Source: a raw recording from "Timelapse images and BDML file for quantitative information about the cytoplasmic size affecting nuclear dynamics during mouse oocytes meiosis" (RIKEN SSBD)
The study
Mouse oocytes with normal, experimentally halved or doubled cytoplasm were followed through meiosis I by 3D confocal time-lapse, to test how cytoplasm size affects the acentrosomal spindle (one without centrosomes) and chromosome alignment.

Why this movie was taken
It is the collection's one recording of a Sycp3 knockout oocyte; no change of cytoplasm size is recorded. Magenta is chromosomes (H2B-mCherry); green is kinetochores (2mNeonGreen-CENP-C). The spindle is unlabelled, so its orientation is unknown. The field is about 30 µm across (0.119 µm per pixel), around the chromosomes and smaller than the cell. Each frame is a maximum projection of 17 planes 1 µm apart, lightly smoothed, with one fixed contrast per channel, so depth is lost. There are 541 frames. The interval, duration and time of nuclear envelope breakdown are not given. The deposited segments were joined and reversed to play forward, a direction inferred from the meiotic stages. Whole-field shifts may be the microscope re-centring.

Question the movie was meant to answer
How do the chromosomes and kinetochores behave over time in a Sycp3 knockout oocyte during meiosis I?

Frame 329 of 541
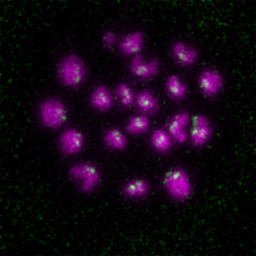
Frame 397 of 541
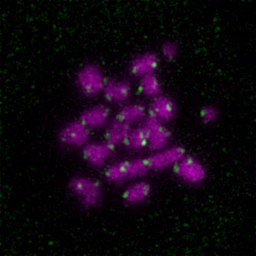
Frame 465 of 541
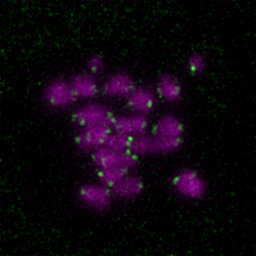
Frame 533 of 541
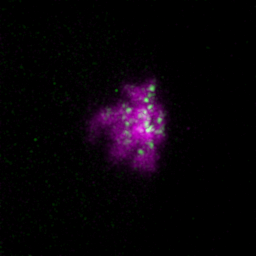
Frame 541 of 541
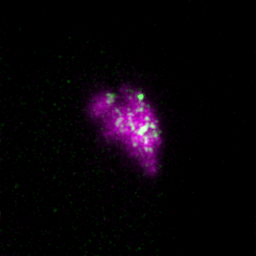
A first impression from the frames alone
The two univalents converge near the spindle equator shortly before anaphase. Seen: the two small bodies lie about 12 µm apart on opposite polar sides at frame 465. At frame 494 they are only about 2.5–3 µm apart on the same flank near the middle of the group, and at 510 about 5 µm apart, still near the middle. The notes record only the 510 position. Known: a univalent can balance at the equator if its two sister kinetochores attach to opposite poles, and this would also lower its checkpoint signal. Inference: both univalents may have shifted to sister biorientation just before anaphase, which would explain why division was permitted. However, only one then appears to divide. Chance meeting or overlap in depth is the alternative.

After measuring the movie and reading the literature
Two oscillating unpaired chromosomes briefly meet before division
In one Sycp3-knockout mouse egg cell, two unpaired chromosomes met near the middle of the dividing group shortly before division, no more closely than chance swings could give, and then one moved off and stayed whole while the other split in two.

What could not be shown comes first. Sister attachment and checkpoint state were not recorded, depth is lost, and there is one meeting in one oocyte. The chance test has low power, and no aligned sister pair was seen on the chromosome that later split.

A univalent, a chromosome without a partner, can be towed whole to one pole, or attach its sisters to opposite poles, balance and split. The first reader saw two small bodies meet before anaphase and proposed that both had made the second choice, which permitted division.

The meeting is real in projection. Separation falls from 11.9 µm at frame 465 and 12.3 at 479 to 2.7 at 494, stays below 3 µm for 14 frames (493-506), then rises to 6.8 at 513. At 494 the pair was still right of centre; both were near the equator at about 498-505. The decoded frames are not duplicates, re-centring cannot change a separation, and averaging played no part in the tracks. Projection may exaggerate the closeness.

A joint switch is not supported. Body A had changed side about five times before frame 491, partly by eye. B had visited the equator for 7 frames around 471 and returned to +7 µm. Shifting one track against the other gives as much joint time near the equator in 27% of shifts. When two CENP-C foci could be found during the meeting, they lay within 30° of the axis in 0 of 7 frames for A and 1 of 10 for B. B then moved off to 6.1 µm before anaphase and travelled right undivided.

Against pure chance, A's last stay near the equator (28 frames) is its longest, about twice the earlier longest. It then became two pieces, each with about half its chromosome signal. Late biorientation of A alone is therefore plausible, inferred from its fate; foci at 506-513 were found in only 2 of 8 frames. B carried more CENP-C signal in 26 of 29 frames before the merge and 8 of 8 after, so a swap of identities is unlikely.

The checkpoint idea is untested and not needed: published work says rare achiasmatic chromosomes or misaligned bivalents do not affect this division (PMC3898714). A third, large body also reached the equator, from 9.2 to 1.4 µm, in the same period.

The nearest paper opened, PMC4507009, reports independent univalent oscillation with Sycp3 knockout as reference, and a Sycp3 knockout movie ending in unbalanced predivision. What remains is one chance-compatible meeting. The probable source, Kyogoku & Kitajima 2017, could not be read.

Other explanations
1. Both univalents shifted to sister biorientation just before anaphase: about 5%. For: both were within 2 µm of the equator for 9 frames. Against: foci pairs within 30° of the axis at 490-505 in 0 of 7 (A) and 1 of 10 (B) frames; B left and stayed whole. Background gives false pairs in 17 of 212 patches, and depth hides some pairs.

2. Only A settled by biorienting late, about 486-513, non-randomly: about 20%, compatible with the best explanation for B. For: its longest stay and its split. Against: no aligned sister pair seen.

3. The shift permitted division through the checkpoint: at most 5%, untested; no checkpoint reporter. Against: B was off the equator at onset; the abstract of PMC3898714 says rare achiasmatic chromosomes or misaligned bivalents do not affect the first division. A third large body moved from 9.2 to 1.4 µm in the same period.

4. Physical association or re-pairing: about 5%; depth unknown.

5. Projection exaggerating the closeness: likely in part; cannot by itself create B's 5-7 µm along-axis excursions unless the spindle is strongly tilted. A/B swap: under 5% after the CENP-C identity test.

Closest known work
PMC4507009 (opened; Sakakibara et al. 2015) is nearest. Same: univalents oscillating independently between poles, with profiles indistinguishable from those in Sycp3 knockout oocytes; a Sycp3-/- movie in which 'the set of univalents underwent unbalanced predivision' (the outcome here); fixed univalents often bioriented on the plate. Differs: 2mEGFP-CENP-C, 3D tracking at 3-min intervals. Left as new: only this one projected meeting before anaphase, not seen in the passages read; not a new mechanism.

PMC3898714 (passages opened): univalents and the checkpoint; Mlh1 and Rec8 oocytes rather than Sycp3.

PMC4755749 (passages opened): human fixed univalents, 95% aligned in the spindle centre.

PMC12457643 (passages opened): used to identify the probable source. Kouznetsova et al. 2007: seen only in a reference list, not opened.

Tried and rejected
Automatic backward linking of A from 450 locked onto a bivalent by about 440 and was discarded; 378-449 was read by eye. Averaged CENP-C patches cannot test sister orientation: averaging merges foci and the spread is limited by the mask; B's 484-489 average itself looks two-lobed, so my earlier claim that B was one compact focus in every window is withdrawn, and its along-axis SD range is 0.42-0.55 µm. It was replaced by per-frame pair finding, which recovers pairs in at most 10 of 16 frames and was not validated on a known bioriented pair. The A/B swap was tested by CENP-C brightness and not supported. Integrated signal at 465 (A 28.6, B 35.8, large body 188) shows that both are small, not their copy number. The record's 'about 271 distinct' frames was not reproduced.

